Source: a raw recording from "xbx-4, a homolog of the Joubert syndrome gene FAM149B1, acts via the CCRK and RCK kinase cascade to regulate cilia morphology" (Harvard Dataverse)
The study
The authors study XBX-4, the worm homolog of the Joubert syndrome protein FAM149B1, in sensory cilia. The collection holds live GFP time-lapses of amphid, AWA and phasmid cilia in wild type and in dyf-18 mutants (DYF-18 is the worm's CCRK kinase), with kymographs and particle velocities. All deposited recordings are included, whether used for kymographs or filed as not moving or discarded.

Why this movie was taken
It is one of the wild-type phasmid recordings, filmed in the tail of a live worm. Grey is XBX-4::GFP, expressed from the xbx-4 promoter (promoter and tag order inferred from the file name). Dendrites and tissue autofluorescence may also be visible; no label identifies individual structures. Single focal plane, one channel (488 nm), full field 512 x 512 px at 0.133 µm per pixel (about 68 µm across); 226 frames, 0.301 s apart, 0 to 67.7 s. No stimulus is recorded; age, immobilisation method and orientation are unknown. Light smoothing, fixed contrast with gamma 0.5, so the brightest spots may clip; no bleach, drift or focus correction was applied for this version.

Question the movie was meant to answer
How is XBX-4::GFP distributed in wild-type phasmid cilia, and do any labelled particles move along them, in which direction and how fast?

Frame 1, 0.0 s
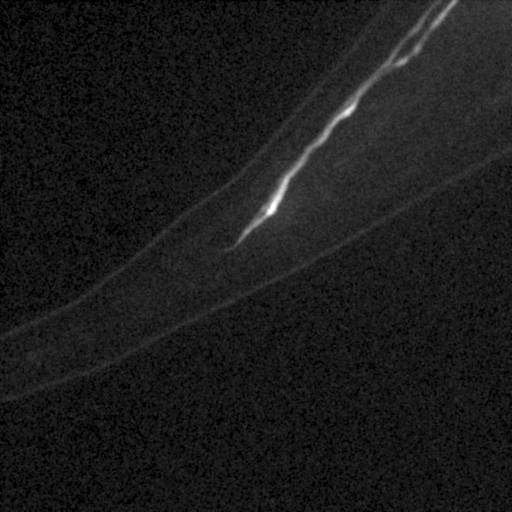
The phasmids are paired sensory organs in the worm's tail. On each side, the PHA and PHB neurons send dendrites backward from the lumbar ganglion, and each dendrite ends in a cilium that reaches toward the outside through a channel made by glia. In other work on worm cilia, kinesin-II and OSM-3 carry intraflagellar transport (IFT) trains tipward at roughly 0.7 µm/s in the middle segment and faster beyond it, and dynein returns them. XBX-4's mammalian homolog is linked to CCRK-family ciliary kinase signalling, so the recording asks whether XBX-4 rides these trains or mainly sits in place; 0.3 s sampling is fast enough to follow them.

XBX-4::GFP already fills the dendrites, so it is not confined to cilia. Two labelled processes converge and run together toward the tapering tail, whose cuticle shows as faint outlines. The protein is concentrated at a swelling where the bundle narrows, probably the dendrite endings and ciliary bases. The thinner, dimmer stretch of about 8 µm beyond it fits the phasmid cilia, with signal fading toward the tips. Another bright spot, about 17 µm nearer the cell bodies, could be a dendritic varicosity or a local accumulation. No separate trains stand out within the ciliary signal, and one frame cannot show transport.

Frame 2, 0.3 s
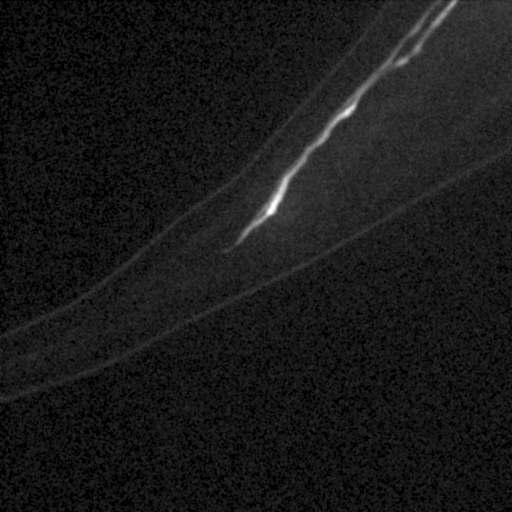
XBX-4 keeps the same distribution over this 0.3 s. The protein still fills the dendrites, is most concentrated at the presumed ciliary bases, and fades along the cilia to a faint distal end. The second bright spot, nearer the cell bodies, also stays put, so neither accumulation is moving at a speed visible over one interval.

This does not argue against transport. A train moving at the roughly 0.7 µm/s known from other worm cilia would advance only about 0.2 µm here, less than the width of the blurred ciliary signal, and would be hard to separate from the surrounding XBX-4. A steady pattern can also hide exchange: molecules could be diffusing or binding and releasing at the base while the total there stays constant. Telling a retained pool from a moving one will require following displacements over several seconds.

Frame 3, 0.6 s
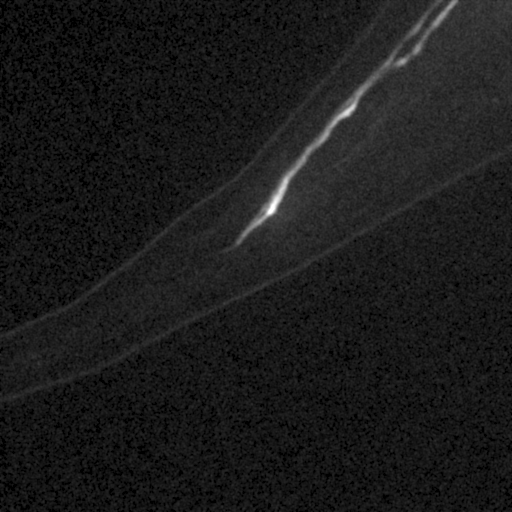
XBX-4 stays put again: its main concentration remains at the presumed ciliary bases, the second accumulation keeps its place along the dendrites, and the ciliary signal still fades toward the tips. No labelled particle can be followed out of the bases or along the cilia. Both accumulations have now held their positions for 0.6 s. A single compact IFT train at about 0.7 µm/s would have moved roughly 0.4 µm by now, so neither accumulation behaves like one, although smaller trains could still pass unseen through the bright pool.

The second accumulation looks slightly less compact, and a faint line in the tissue beside the dendrites is a little easier to see, perhaps a neighbouring process or autofluorescent tissue. A slight change in focus or tail posture could explain both, so I would not read them as XBX-4 redistributing.

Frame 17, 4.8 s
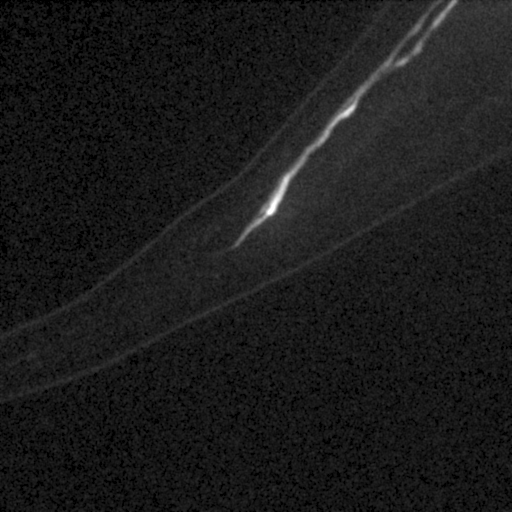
XBX-4 keeps most of its protein in place over these 4.2 s, while a small part may be moving. The concentration at the presumed ciliary bases and the one nearer the cell bodies both hold their places along the dendrites. Cargo travelling steadily at about 0.7 µm/s would have covered nearly 3 µm, so the bulk of neither is moving that way. Binding at the base or a wider dendrite ending could each hold the signal there while individual molecules still exchange.

Just beyond the base the signal looks split into two close strands about 1 µm apart, which would fit the PHA and PHB cilia lying side by side. No single spot can be followed along them. Across all frames so far, though, the faint fluctuations in the first 5 µm of the cilia run more often toward the tips than back, as expected if some XBX-4 rides anterograde IFT; the stretch is too short to give a reliable speed. The distal end can be traced to about 10 µm at 4.8 s, against about 9 µm at the start, but its signal is close to the noise, so a single-frame change in reach says little about growth or delivery.

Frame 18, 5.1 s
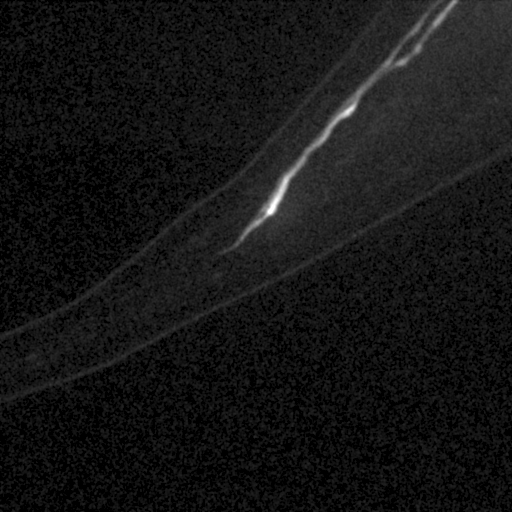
The distal ends of the cilia carry more visible XBX-4 signal at this moment, with no clear cause. The stretch 6.5 to 8 µm beyond the base rises by more than half in one interval, and a faint, bent trace becomes a clearer line. Part of the clarity comes from a background drop over the whole field in this one frame, but the signal above background rises too. IFT at 0.7 to 1.3 µm/s, speeds known from other worm cilia, would carry protein only 0.2 to 0.4 µm in 0.3 s, too little to fill that length from the base, and ciliary growth is far slower. XBX-4 already in the neighbouring stretch could have moved in, or the thin end could have come slightly into focus. The tail outline does not shift measurably, so nothing here shows that the tail moved.

The pools at the presumed ciliary bases and along the dendrites stay in place, as does the fork where the two dendrites meet. No particle can be followed along the cilia.

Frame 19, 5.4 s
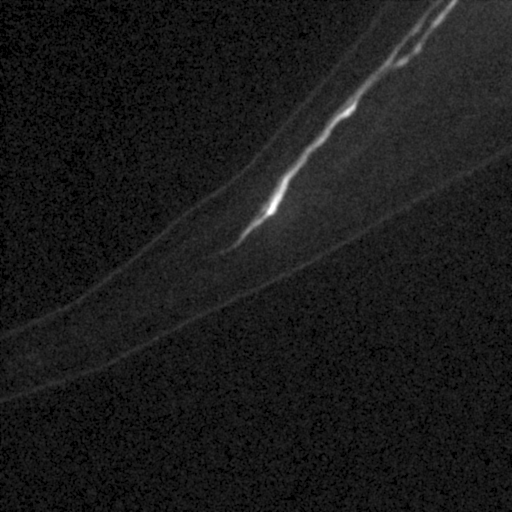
The distal ends of the cilia change appearance again while the rest of the XBX-4 pattern holds. The terminal stretch is about a third dimmer than at 5.1 s, yet a faint trace reaches about 10 µm from the base, roughly 1 µm further than a moment ago and as far as at 4.8 s. Covering that in 0.3 s would take over 3 µm/s, more than twice the IFT speeds known from worm cilia, so this is unlikely to be transport or growth. More likely, a thin distal segment carrying little XBX-4 sits at the limit of detection, and noise or slight focus changes decide how much of it is seen. The 8 µm estimate for the ciliary stretch may therefore be too short.

The pools at the presumed ciliary bases and along the dendrites remain in place, and no particle can be followed between them or along the cilia. The slight overall brightening is the whole field, including the area outside the worm, recovering after one darker frame, so it does not report more XBX-4.

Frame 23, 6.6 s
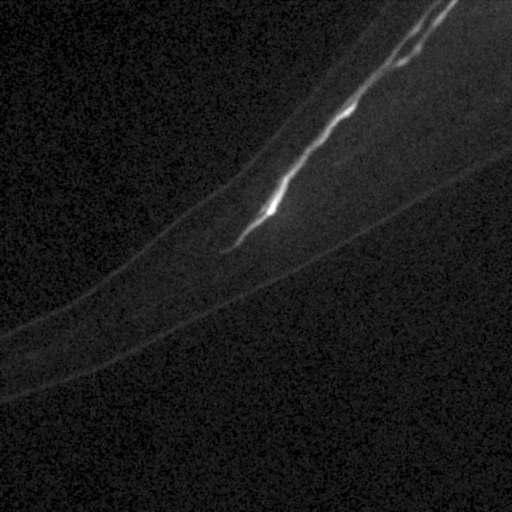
XBX-4 keeps its main concentrations in place. Over 1.2 s the pools at the presumed ciliary bases and along the dendrites do not move, whereas cargo moving steadily at about 0.7 µm/s would have advanced roughly 0.8 µm. No single labelled particle can be followed along the cilia.

The faint extension beyond about 9 µm weakens, partly returns at 6.3 s and is weaker again by 6.6 s, leaving a short hooked end. XBX-4 passing through the thin distal segment, a slight focus change, or noise at this low signal could each produce that; these few frames do not separate them, and the tail outline gives no sign of movement.

A short second strand separates more clearly beside the base, probably the neighbouring PHA or PHB ending. The beads along the dendrites above the fork keep the same places and nearly the same contrast, so they are fixed swellings or local accumulations of XBX-4, not dendritic cargo in motion.

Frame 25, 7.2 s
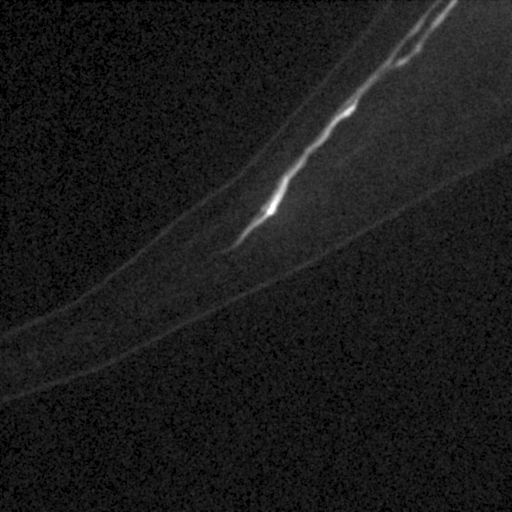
XBX-4 keeps its main pools in place, but its weak distal signal now hints at movement toward the tips. Between 4.8 and 7.2 s the faint fluctuations beyond about 5 µm shift outward more than inward, the clearest of them at roughly 0.9 µm/s, from about 6 µm toward 8 µm beyond the base. That is within the IFT range known from worm cilia. With so few frames and so little light I would treat it as a hint, not a tracked train.

Over the last 0.6 s alone the distal end barely changes and can still be traced about 9 µm from the base. The second strand beside the base is less distinct, as a slight focus change or noise could explain, but the tail outline does not move measurably, so nothing shows the tail rocking back to an earlier position. The beads on the dendrites above the fork hold their places and contrast, as do the pools at the presumed ciliary bases and along the dendrites.

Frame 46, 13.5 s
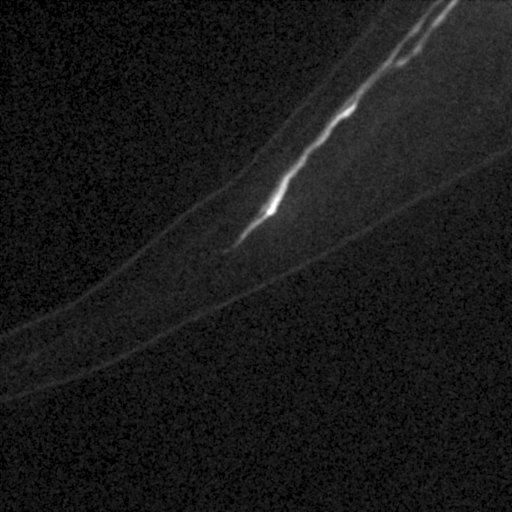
XBX-4 keeps its steady distribution for another 6.3 s. At about 0.7 µm/s, an IFT train would have travelled over 4 µm in this interval, and since the recording began it could have crossed the whole 8 to 9 µm ciliary stretch. Yet the pools at the presumed ciliary bases and along the dendrites hold their places, and no single particle can be followed between or beyond them. Within this interval the faint fluctuations along the cilia show no clear preferred direction. A steady profile could still hide a small moving fraction or balanced traffic in both directions.

The faint distal extension is about as long and as bright at 13.5 s as at 7.2 s, so the ciliary endings show no net change. The dendritic accumulation is as bright as before. The dendrites above the fork have become slightly dimmer while the stretch between the accumulation and the bases has become slightly brighter; opposite changes of this kind fit a slow drift of the focal plane better than bleaching or XBX-4 export.

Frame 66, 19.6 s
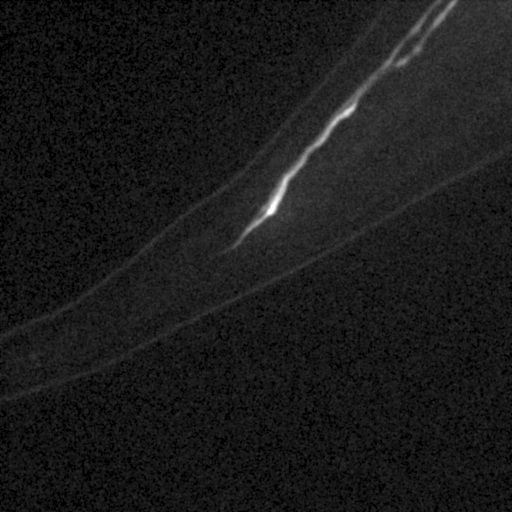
XBX-4 remains steadily distributed, and at almost 20 s that persistence begins to say something about how the peaks are held. Freely diffusing cytosolic protein typically spreads over a micrometre or more within about a second, so a loose surplus would have flattened by now. Yet the concentrations at the presumed ciliary bases and along the dendrites remain sharp and in place. Either the processes are wider there and hold more XBX-4, or the protein binds locally and is continually replaced; a volume marker or photobleaching would separate these.

No particle can be followed along the cilia, although IFT at about 0.7 µm/s would advance roughly 4 µm over this interval, and the faint fluctuations run about equally in both directions. Weak trains could still be hidden. The hooked distal end becomes a straighter, fading line, but it still reaches about 9 µm from the base, so the ciliary ending has neither grown nor shortened.

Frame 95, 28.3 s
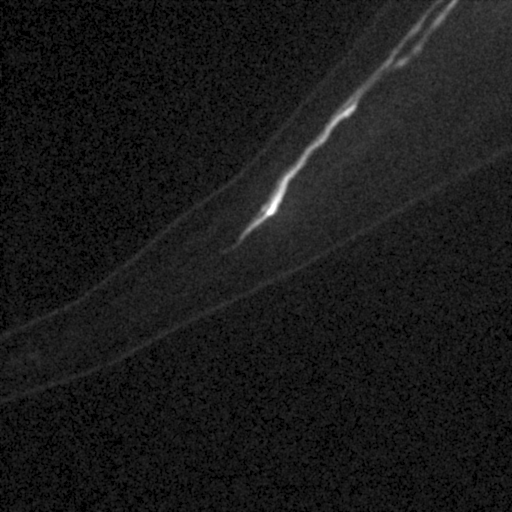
XBX-4 now shows its clearest sign of transport: part of it moves toward the tips. Between 19.6 and 28.3 s the weak fluctuations in the first 5 µm beyond the bases run outward much more than inward. The strongest, from about 25.0 to 27.4 s, advances from near 1 µm to near 4 µm at about 1.2 µm/s. Phasmid IFT components in other work start near 0.5 µm/s at the transition zone and exceed 1 µm/s further out (PMC9300729), so anterograde IFT is a good match. It is a small ripple on a much larger steady signal, and no matching return flow is clear.

The pools at the presumed ciliary bases and along the dendrites have not shifted. The distal end is hooked and still reaches about 9 µm. The dendritic accumulation and the dendrites above the fork are dimmer than at the start, while the stretch nearer the bases is brighter. Bleaching would dim all of them, so a slowly drifting focal plane is likelier, and there is no sign of XBX-4 leaving the accumulation.

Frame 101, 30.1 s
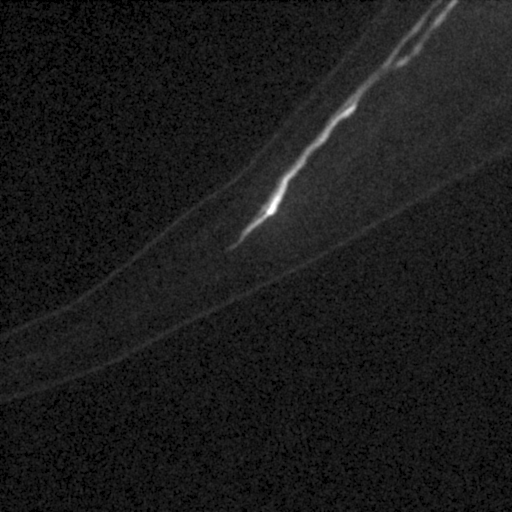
XBX-4 keeps its main pools in place over these 1.8 s. Its concentrations at the presumed ciliary bases and along the dendrites stay about 17 µm apart, and neither moves toward the other or sheds a particle that can be followed. An IFT train at about 0.7 µm/s would have advanced roughly 1.3 µm along the cilia; six frames are too few to show a direction here.

The faint hook at the distal end comes and goes, leaving a straighter end just under 1 µm shorter by 30.1 s. Signal beyond 8 µm falls by about half while the stretch just inside it, at 6.5 to 8 µm, roughly doubles. Dynein-driven return would shift signal inward like this, but so could a slight change in which part of the thin ending is in focus, and no steady inward movement links the two stretches. The tail outline and the second strand beside the base do not change measurably, so neither points to a tilt of the tail.

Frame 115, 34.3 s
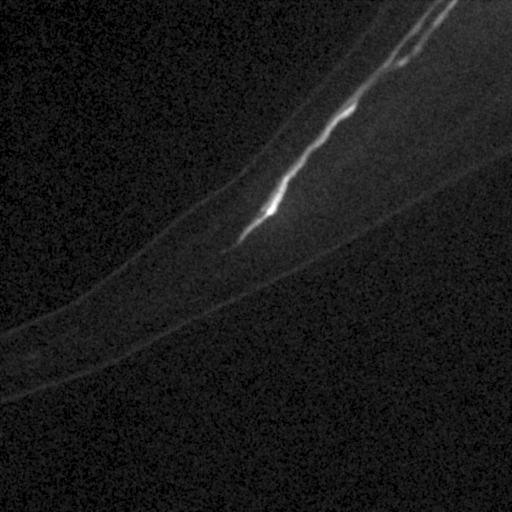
XBX-4 keeps its steady distribution for another 4.2 s. IFT at about 0.7 µm/s would cover roughly 3 µm in that time, yet the concentrations at the presumed ciliary bases and along the dendrites do not move, and no single particle can be followed along the cilia. A small spot where the dendrites fork also stays put, so it is probably a bend or local swelling and not cargo.

The ciliary signal falls steeply, about threefold between 4.5 and 6 µm beyond the base, and a much fainter, angled piece continues for another 2 to 3 µm. That piece varies from frame to frame at a signal level close to the noise, so its return is not evidence of growth or tip delivery. The fall is a graded one, not a sharp edge. It may mark the change to the thinner distal segment, where singlet microtubules and a smaller volume would hold less XBX-4. That is a guess without a segment marker, and tilt could exaggerate it.

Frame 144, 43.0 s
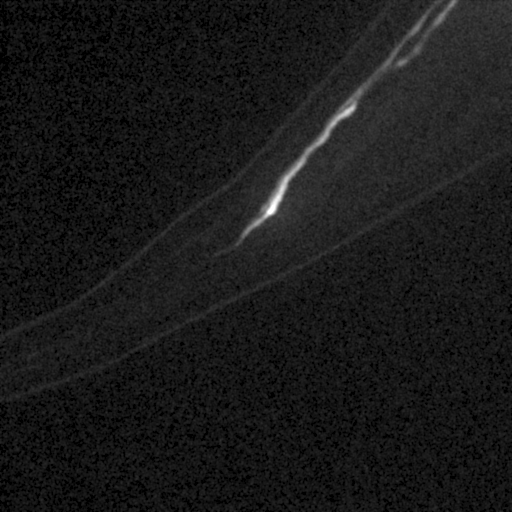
XBX-4 keeps its main concentrations in place. In these 8.7 s an IFT train at about 0.7 µm/s would advance roughly 6 µm, yet the pools at the presumed ciliary bases and along the dendrites do not shift. No single particle can be followed along the cilia; the weak fluctuations near the base lean toward the tips again, but not clearly enough in this interval alone. The dendritic pool and fork spot look slightly less bright, with no visible outflow, and the stretch nearer the bases does not dim with them, so focus is likelier than export or bleaching.

The faint distal piece now reaches about 10 µm from the base. The point where the ciliary signal falls away lies roughly half a micrometre nearer the base than at the start, while the outermost stretch is somewhat brighter. Such slow, opposite changes fit a slightly tilted cilium drifting through the focal plane, though slow redistribution of XBX-4 is not excluded. Phasmid and amphid cilia are about 7 µm long in other work (PMC9300729), so the bright swelling I called the base probably includes some of the dendrite ending.

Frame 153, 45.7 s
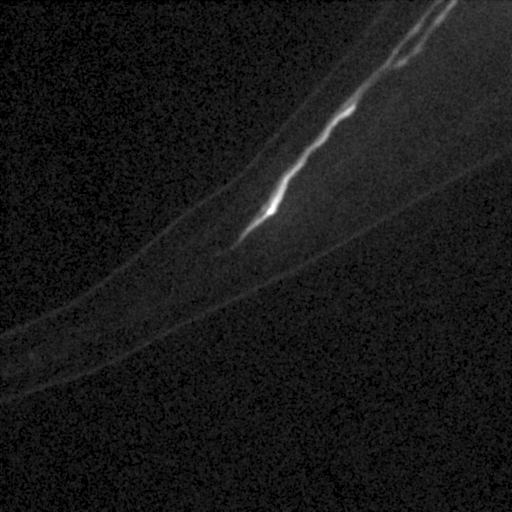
XBX-4 stays concentrated at its two main sites for another 2.7 s, enough for an IFT train at about 0.7 µm/s to cover nearly 2 µm. The pools at the presumed ciliary bases and along the dendrites hold their places. No single particle can be followed by eye between them or along the cilia, but the weak fluctuations in the first 5 µm again run more outward than inward, as some XBX-4 moving by anterograde IFT would produce.

The faint distal piece dims for about 0.3 s near 45.2 s and has recovered by 45.7 s, when its outermost part is as bright as at 44.5 s. It has therefore not been lost, and neither ciliary shortening nor dynein-driven return is needed to explain the flicker.

This outer piece now looks separated from the brighter stretch by a dimmer gap. It does not travel, so it is probably not a train leaving the tip. The drop in signal could be where one of the paired cilia ends or leaves focus while its neighbour continues, an alternative to the segment boundary I suggested.

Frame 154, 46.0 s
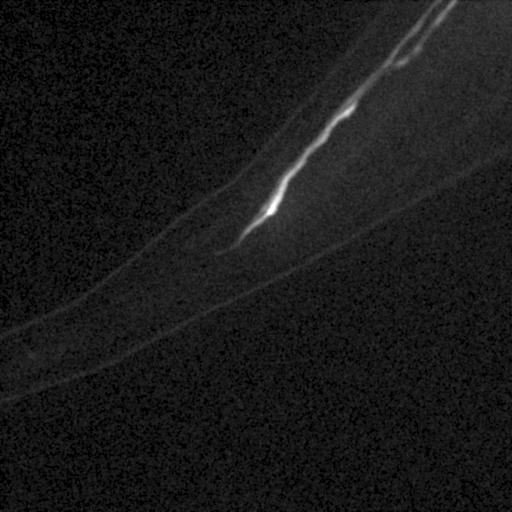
XBX-4 does not redistribute over this 0.3 s. Its pools at the presumed ciliary bases and along the dendrites stay in place, and no particle can be followed along the cilia.

The faint distal piece, which looked detached at 45.7 s, now appears joined to the brighter stretch by a thin curved line, making a hook that ends between 9 and 10 µm beyond the base. The total signal in this region is essentially unchanged, so XBX-4 did not fill a gap. Filling more than 1 µm in one interval would also need roughly 4 µm/s, several times known IFT speeds. The apparent gap was probably noise, or a slight focus difference, in a weak but continuous signal.

The piece is therefore probably part of a continuous ciliary process and not a separate XBX-4 particle. This continuity does not settle what the drop in signal represents: it fits a thinner distal segment, but also one paired cilium continuing where its neighbour ends or leaves focus.

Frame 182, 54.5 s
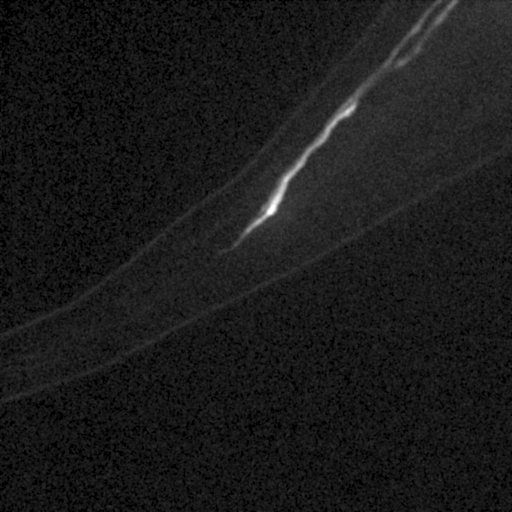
XBX-4 stays in the same steady arrangement over these 8.5 s, in which an IFT train at about 0.7 µm/s would cover roughly 6 µm. The pools at the presumed ciliary bases and along the dendrites hold their places. No single particle can be followed, and the weak fluctuations near the bases lean toward the tips without being decisive in this interval. At IFT speeds known from other worm cilia, 54 s is time for at least two round trips between base and tip. XBX-4 has neither drained visibly from the bases nor built up strongly at the tips, so outward movement must be small or balanced by return, by transport or diffusion.

The distal hook persists for most of the interval and still reaches about 9 µm at its end, so the ciliary ending has not clearly changed. The dendritic pool and fork spot look slightly dimmer without visible outflow. The dendrite between that pool and the bases has brightened since the start, which bleaching cannot do, so slow focus drift is likelier; clipping limits what can be read from the brightest part of the bases.

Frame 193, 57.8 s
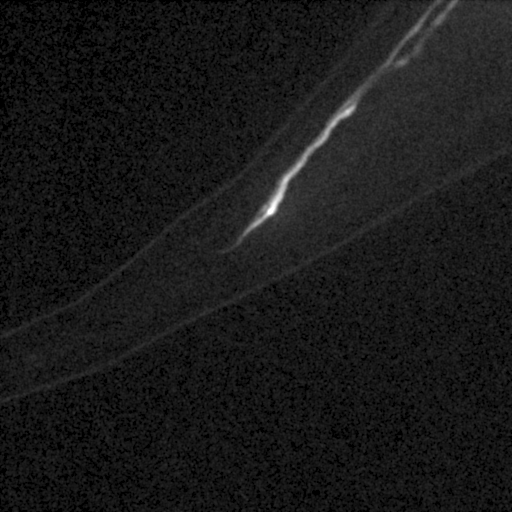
XBX-4 stays concentrated at the same two sites, with no net redistribution over these 3.3 s. An IFT train at about 0.7 µm/s would advance a little over 2 µm, yet the pools at the presumed ciliary bases and along the dendrites keep their places. No single particle can be followed, so any moving fraction is too weak to pick out from the continuous signal in so short a time.

The distal hook, broken at 54.5 s, is a smooth, continuous curve by 57.8 s, but its total signal and its end, about 9 µm from the base, are unchanged. The missing piece was therefore probably noise or slight focus, with no change in the visible length of the cilium. The repeated return of this curve to the same place supports a stable, bent ciliary ending carrying little XBX-4, although the true tip may lie beyond what can be seen.

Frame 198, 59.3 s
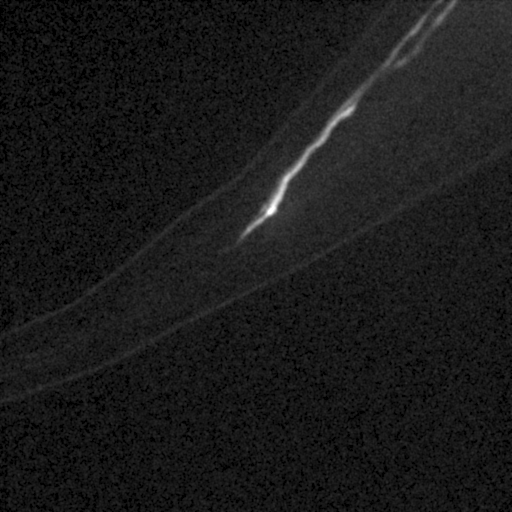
XBX-4 keeps its main pools in place, while a small part again appears to move outward. Taking 54.5 to 59.3 s together, the weak fluctuations in the first 5 µm of the cilia run more toward the tips than back, as anterograde IFT would produce. In the last 1.5 s alone a train at about 0.7 µm/s would advance only about 1 µm, and no single particle can be followed.

The distal hook weakens, partly returns and by 59.3 s has lost nearly half its signal, although a trace still reaches about 9 µm from the base. The distal piece therefore loses brightness without withdrawing, which fits less XBX-4 in the stretch at that moment or a stable ending slightly out of focus; no inward-moving signal suggests dynein-driven return. The brighter stretch now falls away nearer 5 µm than the 6 µm seen at the start, a slow change that also fits focus drift along a slanted cilium.

The tail outline shows no matching movement, so the short dimming of the tips cannot be pinned on the tail tilting.

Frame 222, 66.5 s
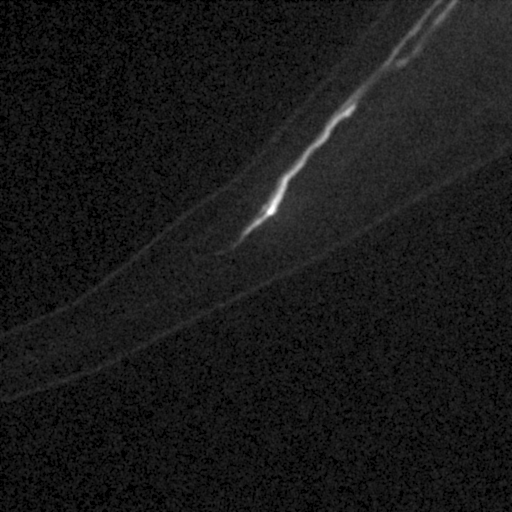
XBX-4 again shows movement toward the tips on top of its steady pattern as the recording nears its end. In these 7.2 s the weak fluctuations in the first 5 µm beyond the bases run outward clearly more than inward, at speeds that fit anterograde IFT, which at about 0.7 µm/s would cover roughly 5 µm. Single particles remain too faint to follow with confidence, and no return flow stands out. The concentrations at the presumed ciliary bases and along the dendrites stay in place.

The distal curve fades by 65.3 s, when its continuous part ends about 7 µm from the base, and is back to about 9 µm by 66.5 s. Recovering 2 µm in 1.2 s would need nearly 2 µm/s, faster than IFT usually runs in worm cilia but close enough that the flicker alone does not rule out arriving XBX-4; noise and slight focus change remain simpler readings. A faint speck seen further out in one frame is not sustained, so there is no reason to extend the cilium beyond about 10 µm.

